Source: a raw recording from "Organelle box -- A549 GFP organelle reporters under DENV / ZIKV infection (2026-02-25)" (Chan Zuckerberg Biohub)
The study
Live A549 human lung adenocarcinoma cells, with one GFP-tagged organelle marker per well, were imaged in 3D every 6 hours on a spinning-disk confocal in two uninfected wells, a Dengue-virus well and a Zika-virus well. For this marker there are 16 uninfected, 9 Dengue and 9 Zika fields.

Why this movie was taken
It is one uninfected control field (well B5), a reference for the infected wells; nobody chose it for what it shows. Left: GFP-tagged GOLGA2, a Golgi apparatus marker, as a maximum projection that may not span the whole cell depth, shown with gamma 0.7; the brightest parts can saturate. Only a minority of cells on this plate appear to carry the tag. Right: label-free phase of the same field, one plane. There are 4 frames, at 0, 6, 12 and 18 h after the first; filming began a few hours after virus was added to the infected wells. Scale 0.352 µm per pixel; no scale bar or clock is described. Cells can move, divide or detach unseen between frames. Bleaching, drift and focus are uncorrected. Fields of one well may overlap and are not independent replicates.

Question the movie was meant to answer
What do the Golgi marker and the cells look like over 18 h without virus, and does anything change?

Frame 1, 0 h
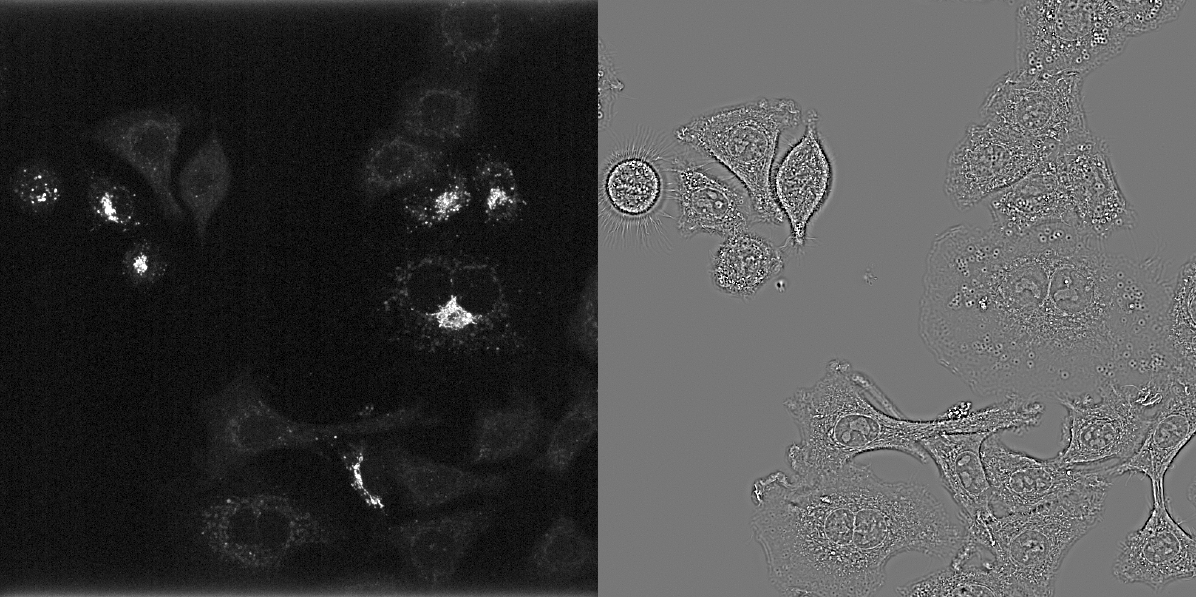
These A549 lung carcinoma cells carry a GFP tag on GOLGA2 (GM130), a matrix protein on the cis face of the Golgi, where cargo arrives from the ER. From other work, GM130 helps tether incoming vesicles and link stacks into a ribbon, which dynein gathers along microtubules near the centrosome. Dengue and Zika virions pass through the Golgi to mature, so this uninfected field shows how much the organelle varies without virus.

About seven cells have clear Golgi signal. In most, GOLGA2 is gathered into one juxtanuclear cluster. The large, well-spread binucleate cell holds a dense, meshed Golgi in the cleft between its nuclei, suggesting that both share one organizing centre; it probably failed cytokinesis or fused. A slender cell below stretches its Golgi into a strip beside its nucleus, while two neighbours above the binucleate cell have looser, more punctate clusters. The round cell fringed with retraction fibres is probably in mitosis: its GOLGA2 is split into scattered spots, as expected when mitotic kinases dismantle the ribbon. Fragmentation therefore already occurs here without infection.

Other cells show only dim haze or perinuclear granules, which could be weak tagging or autofluorescence. Most cells are spread and attached, with open space around them.

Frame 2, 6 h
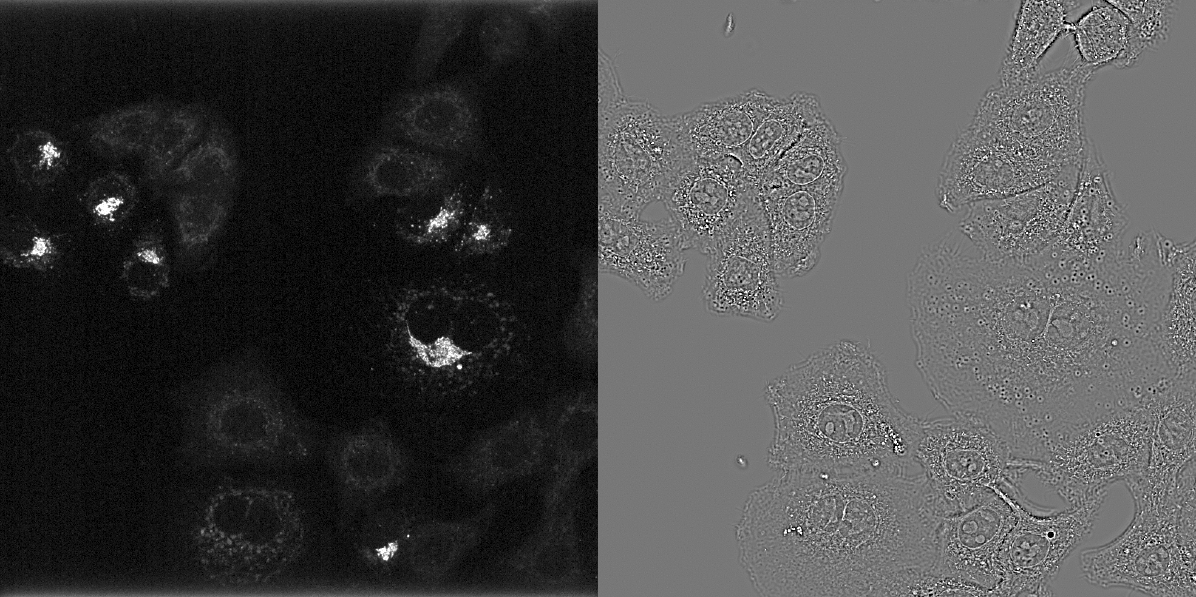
The tagged mitotic cell has probably finished dividing and rebuilt its Golgi. The round cell is gone, and two flat cells now occupy that area near the field's edge, each with one compact GOLGA2 cluster. This supports the mitotic reading, though the division itself fell between frames and a cell could have crawled in. From other work, GM130 is dephosphorylated at mitotic exit, vesicles fuse into stacks, and dynein regathers them, well within 6 h. The two dim cells beside it appear to have become four, so this island is probably proliferating.

The binucleate cell has not divided. Its Golgi remains one mass but now spreads as a crescent along one nucleus, with a thin extension, so the ribbon remodels without fragmenting.

Below, the strip-like Golgi is gone; a compact cluster about 25 µm away is probably the same cell's, relaxed as the cell moved and changed shape. The long-armed cell nearby has retracted its process and spread. The two neighbours above still combine clusters with scattered puncta.

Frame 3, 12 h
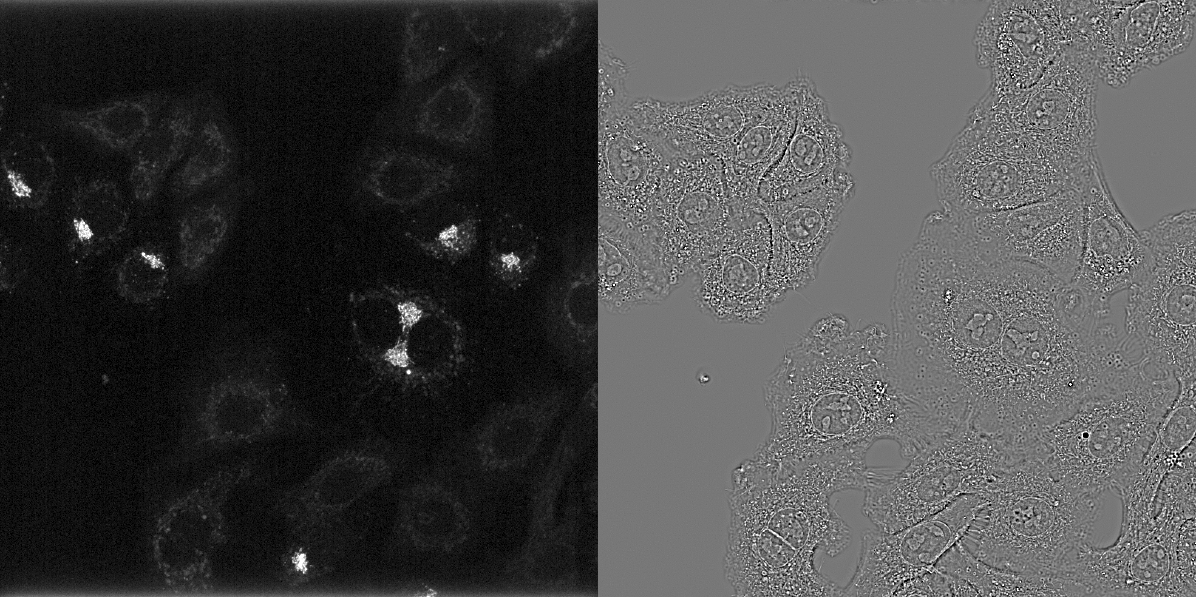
The binucleate cell has redistributed its Golgi without scattering it. The 6 h crescent is now two dense GOLGA2 lobes, about 15 µm apart at opposite ends of the cleft between the nuclei, joined by a thin strand. The nuclei may have pinched one mass as they shifted, or two centrosomes, common in binucleate cells, may each gather a lobe. The second reading would weaken the earlier idea of one shared organizing centre. In RPE1 cells the ribbon extends around the nucleus in S and G2, then gathers into two compact masses at the separated centrosomes shortly before mitosis (PMC7290758), so preparation for division is a third possibility; but this cell is still spread, with clear nucleoli and no rounding, and no centrosomes are labelled.

Its two neighbours above have moved apart, their Golgi now about 23 µm from each other instead of 15, and a smaller share of their GOLGA2 lies in outlying puncta, so looseness here is reversible. In the left island, three tagged cells keep compact Golgi; the fourth cluster has probably left the field. The tagged cell at the bottom has moved its Golgi about 31 µm and its nucleus about 20 µm, still with one cluster, consistent with migration. The large dim binucleate cell nearby has narrowed, opening a gap, while others remain spread and attached.

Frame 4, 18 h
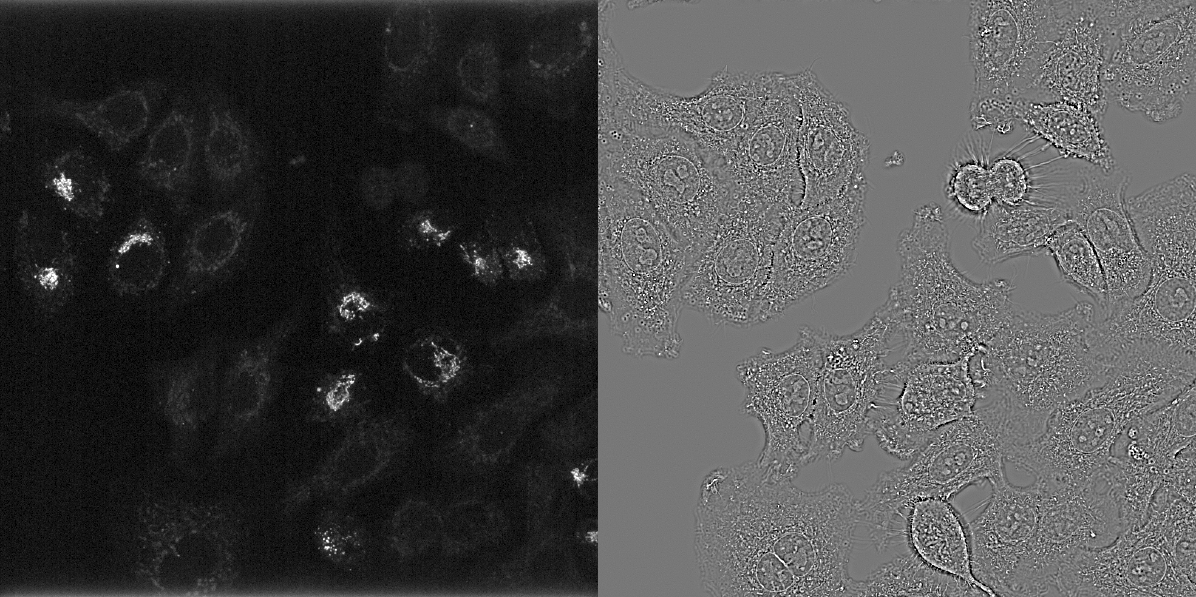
The binucleate cell has probably divided into three. Its spread two-nucleus body is gone, and three separate cells there each hold their own GOLGA2 mass, with a few fragments beside the upper one. Together they carry about as much GOLGA2 signal as the parent did at 12 h, and a bright round spot like the one beside the parent's Golgi now sits beside the lower-left cell's, which supports descent from it. Binucleate cells often carry extra centrosomes, so a multipolar spindle could yield three daughters; the division went unseen, and a tagged cell could have moved in. Three daughters would fit extra centrosomes, but cannot show that centrosomes made the 12 h lobes.

Its two neighbours above are now three tagged cells, so one probably divided too. By signal, the upper cell and the nearer narrow one each carry about half of the left neighbour's GOLGA2, while the other narrow cell matches the right neighbour; the two narrow cells side by side are probably not sisters.

Untagged cells are dividing as well. One dim pair is caught late in cytokinesis, round with retraction fibres, and the formerly long-armed cell has probably become two, with smaller nuclei side by side.

The bottom tagged cell has contracted into a smooth, raised body with a tail; its compact Golgi has broken into puncta and its detected signal has about halved. This is probably early mitosis, though retraction or stress is possible. The left island keeps three gathered Golgi, one stretched along its nucleus, and two more tagged Golgi have appeared at the field's edge. Without virus, the strongest Golgi scattering here accompanies rounding or contraction, probably for division.

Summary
GOLGA2 (GM130) is a matrix protein of the cis-Golgi. From other work, dynein gathers Golgi stacks near the centrosome in interphase, and mitotic kinases disperse them so that daughters can rebuild them. These uninfected A549 cells fit that cycle, although no division of a brightly tagged cell was seen directly. At 0 h most tagged cells held one juxtanuclear Golgi, while a round cell had scattered spots. By 6 h two flat cells with compact Golgi lay in its area, probably its daughters; another field of the same well shows the same sequence. A strip-like Golgi near the bottom had apparently become compact by then, and by 12 h it had moved about 31 µm, consistent with migration. The binucleate cell's Golgi went from one mass at 0 h to a crescent at 6 h and two linked lobes, about 15 µm apart, at 12 h. By 18 h three tagged cells stood there, probably daughters, and one of its two tagged neighbours had probably divided too. Meanwhile the bottom cell had contracted and its Golgi had broken into puncta, a dim pair was in late cytokinesis, and another dim cell had probably become two. The cells kept spreading and apparently multiplying.

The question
This field answers it partly. Without virus, the Golgi is usually one gathered juxtanuclear mass in an attached cell, and this holds in all four frames. Its shape does change: strip to cluster (0 to 6 h), loose to tighter (6 to 12 h), and one mass to two lobes (6 to 12 h). Strong scattering appears in a round cell at 0 h and a contracted cell at 18 h, so fragmentation alone would not indicate infection; cell shape must be checked too. Detected GOLGA2 signal also falls in such cells (about half in the contracted one), so a dimmer Golgi is not loss by itself. I see no progressive Golgi loss or widespread cell death. Six-hour gaps hide the divisions and weaken cell identities, and seven to twelve tagged cells per frame in one field cannot set a baseline rate.

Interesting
1. The binucleate cell's Golgi split into two lobes at 12 h, before three cells appeared at 18 h. The three together carry about the parent's GOLGA2 signal, and one has a bright spot like the parent's beside its Golgi, so I am moderately confident in the division. Its link to the lobes is a guess: in RPE1 cells two compact Golgi masses form at separated centrosomes shortly before mitosis (PMC7290758), but nuclear squeezing could also explain them. Multipolar division occurs in only a minority of tetraploid fibroblasts with normal p53 (PMC3208627), so an incoming cell remains possible. Imaging every 5–10 minutes with centrosome and DNA labels would test this.

2. A second large, apparently binucleate cell, only dimly fluorescent, stayed at the lower left and showed no sign of division through 18 h; a similar cell in another control field also stayed undivided. Binucleate cells may differ in whether they arrest. Extra centrosomes can stabilize p53 and arrest the cycle (PMC5287111), and A549 cells have wild-type p53 (PMC6835885), but p53 did not stop tetraploid cells entering mitosis in another study (PMC3208627). An arrest here is a guess; a cell-cycle reporter with p53 and p21 staining over several days would test it.

3. The 18 h Golgi in the three central cells look looser and more ring-like or meshed than most in the left island at the same time, though one island Golgi is also stretched. They may still be reassembling after division, or reflect altered centrosome number. Compact Golgi are typical of G1 in RPE1 cells (PMC7290758), so lasting looseness would be unusual. My confidence is low; Golgi compactness could be measured against time since a filmed division, with centrosomes counted.

